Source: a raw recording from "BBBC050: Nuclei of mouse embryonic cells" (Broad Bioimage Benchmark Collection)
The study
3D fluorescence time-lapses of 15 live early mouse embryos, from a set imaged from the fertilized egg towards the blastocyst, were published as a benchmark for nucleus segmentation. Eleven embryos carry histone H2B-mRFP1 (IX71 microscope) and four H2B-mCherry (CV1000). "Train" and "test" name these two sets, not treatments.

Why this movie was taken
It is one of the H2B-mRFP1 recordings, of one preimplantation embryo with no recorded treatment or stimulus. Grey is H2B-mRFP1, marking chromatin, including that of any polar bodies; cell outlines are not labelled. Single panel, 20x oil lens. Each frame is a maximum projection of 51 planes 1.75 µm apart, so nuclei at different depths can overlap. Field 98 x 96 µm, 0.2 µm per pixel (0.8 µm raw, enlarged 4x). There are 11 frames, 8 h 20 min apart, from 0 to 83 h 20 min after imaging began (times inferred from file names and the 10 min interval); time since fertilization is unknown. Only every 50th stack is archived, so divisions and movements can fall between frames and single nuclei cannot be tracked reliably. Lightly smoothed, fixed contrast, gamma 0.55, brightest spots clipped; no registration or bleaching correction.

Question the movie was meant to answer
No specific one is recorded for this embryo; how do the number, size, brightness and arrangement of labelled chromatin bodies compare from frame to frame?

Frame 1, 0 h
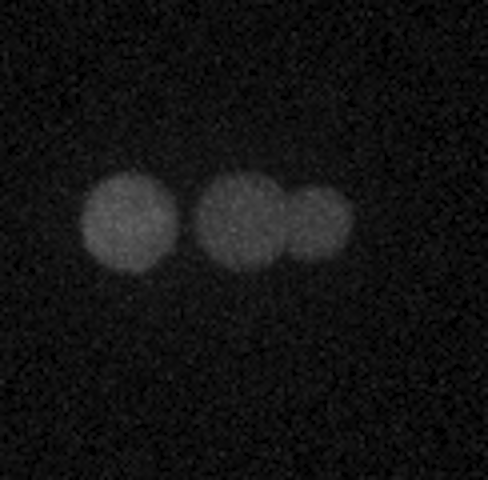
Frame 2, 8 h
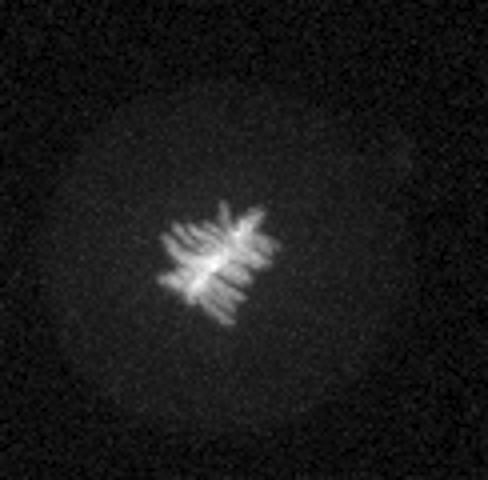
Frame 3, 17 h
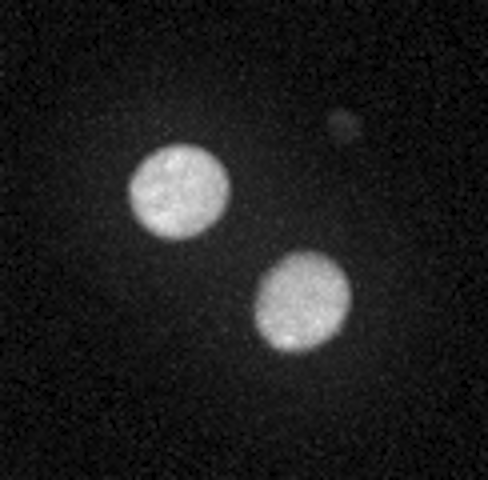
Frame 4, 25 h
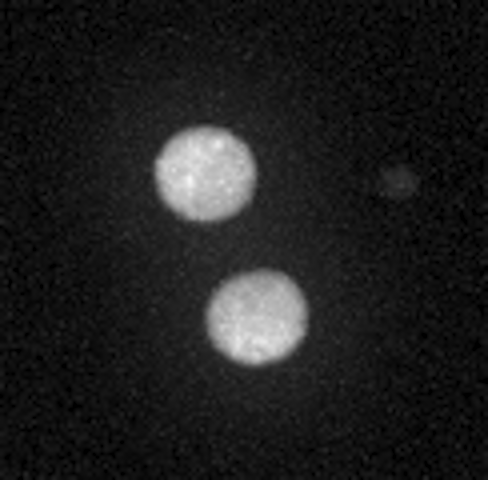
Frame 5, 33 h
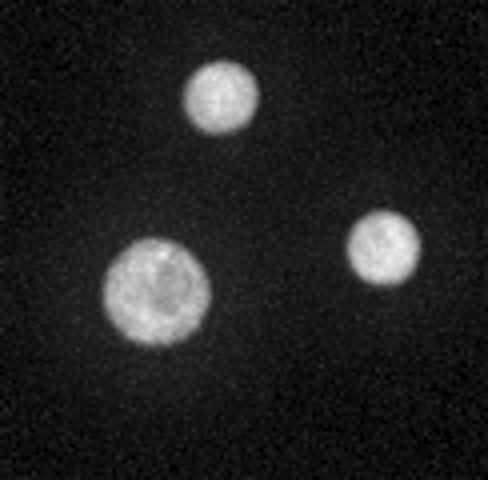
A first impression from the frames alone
Possible three-pronuclear zygote whose chromosomes share one bipolar plate. Frames: three smooth bodies of similar brightness at 0 h become one plate at 8 h, with only a very faint separate spot at the cell's edge. The smallest body carries about 85% of its neighbours' signal per area, far above sibling polar bodies. Inference: an extra pronucleus, and so triploidy, is the best guess. Established: early mouse embryos organise spindles without centrioles, so an extra sperm need not bring extra spindle poles. One bipolar plate and two similar daughters are therefore compatible with dispermy. The chromosomes cannot be counted here.

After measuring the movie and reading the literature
Mouse egg with three pronuclei, one chromosome plate
In one of four recorded mouse embryos, the fertilized egg starts with three nuclei instead of two, shows a single chromosome plate 8 hours later and has two similar nuclei by 17 hours; two sperm entering the egg is the best explanation, but its chromosomes could not be counted.

What cannot be tested comes first. No chromosomes can be counted, no spindle is labelled, and nothing is archived between 0 and 8 h. Triploidy, two sperm, and the entry of all three genomes into the plate are inferences from one zygote.

What is seen is clear, in 1 of 4 embryos opened. At 0 h the zygote has three smooth nuclei, 18.2, 19.0 and 14.4 um across. At 8 h it has one chromosome plate, and the only other distinct object is a weak spot at the cell edge. A body like the third one, added off the plate, would have been found in 53 of 60 placements; the plate hides 9.4% of the cell. By 17 h there are two daughters of similar size, with projected signal ratios of 1.18 and then 1.07.

The smallest body does not look like a polar body. In 3 of 3 siblings the polar body is 8-10 um with 10-23% of a pronucleus's brightness; this body is 14.4 um, with 93% of its neighbour's and 59% of the far body's brightness.

The reader took the small body as the extra one. In the two siblings with two visible pronuclei, one is large and one small, and the male is usually the larger. Two near-large bodies and one small body fit two male and one female pronuclei, so the extra one is more likely large. This favours two sperm over a retained polar body, on two reference embryos.

Several measurements go against or weaken this. Summed pronuclear volume is 1.15 to 1.39 times the siblings' depending on threshold, and the two large bodies alone already reach about 1.09 times, so volume does not show a third genome. The two large bodies are smaller than the siblings' large ones and unequal in brightness. No separate polar body is found at 0 h, where one of sibling brightness would usually have been detected. A diploid zygote with a split genome remains possible at about 23%; in human zygotes small extra pronuclei are mostly of that kind, but smaller. Projection cannot create a third body, though it can hide a polar body or a chromatin mass.

The source paper names embryos 3 and 10 as slow and asynchronous; the passages read do not mention three pronuclei. Its '3-cell stage' of over a day may include pronuclei or a polar body. Since Emb10 stalls too, the extra nucleus cannot be named as the cause.

Three-pronuclear mouse zygotes are known, and a single bipolar division of three genomes was inferred in cattle. What is left is one live mouse example and a useful annotation for this benchmark.

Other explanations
1. Diploid zygote with one genome split over two nuclei, about 23%. For: human zygotes with a small extra pronucleus mostly give diploid blastocysts; the two large bodies alone match a normal total volume. Against: those extra nuclei are small (11.9 um beside 27.8 and 24.8 um; mean 9.8 um in diploid against 15.0 um in the one triploid), while here the smallest is about the size of a sibling's small pronucleus.
2. Digyny (retained second polar body), about 13%, inside the triploid total. Against: one large and two small expected. For: no polar body found at 0 h, and the later one could be the first polar body.
3. Oversized second polar body that shrank by 8 h, about 7%. For: no other polar body at 0 h; the later spot is on the same side, about 22 um away. Against: it would have to fall from 14.4 um and 93% of its neighbour's brightness to a barely visible spot while expression rises; 3 of 3 sibling polar bodies are 8-10 um and 10-23%.
4. Overlap or processing artefact, 3% or less.
Projection: three z-separated bodies side by side are still three bodies, so projection cannot create the third. It can hide a polar body behind the pronuclei or a chromatin mass behind the plate, and it makes brightness depth-dependent. The 8 h 20 min sampling can hide a transient second plate or late congression. No averaging or splicing is involved.

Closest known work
Nearest: PMC8395835 (opened): 3PN mouse zygotes arise in IVF or by injecting two sperm. Same: mouse 3PN. Differs: no first-mitosis chromosomes in the passages read. Left as new: one unplanned mouse case in which three pronuclei, then one plate, then two daughters are seen in the same embryo.
PMC9528162 (opened): bovine polyspermic zygotes; E24, diandric triploid, inferred from haplotypes to have segregated by a single bipolar spindle. Same outcome; differs in species, and genotyped instead of watched.
PMC7575569 (opened): same embryo set; embryo 3 reported as slow and asynchronous, not as three-pronuclear in the text read.
PMC10779150 (opened): polyspermic mouse eggs from eCs-knockout sperm; proposes selection of one sperm nucleus. No live first mitosis in the passages read.
PMC9126567, PMC11224203 (opened): human 2.1PN zygotes mostly diploid; basis for the main rival.
PMC7864974 (opened): mouse pronuclear sizes; excludes zygotes without exactly two pronuclei.
PMC6972754 (opened): mouse H2B-mCherry IVF imaging; takes 2PN as fertilized.
PMC8563290 (abstract opening only): rodent sperm centrosomes are degraded.

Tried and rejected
Summed pronuclear volume as proof of a third genome: threshold-dependent, and two bodies already match a sibling total, so demoted to weak support. Later nuclear size as ploidy readout: 2-cell nuclei 18.1-18.3 um against 15.6-17.3 in the 3 sibling nuclei that fitted; 8-cell nuclei 13.8-17.3 against mostly 12.6-14.6; direction fits triploidy, but stage differs and many fits failed. Plate H2B against siblings: no opened sibling has an archived first metaphase. Counting chromosome arms: not resolvable. Linking three pronuclei to later stalling: Emb10 stalls too, without visible three pronuclei.

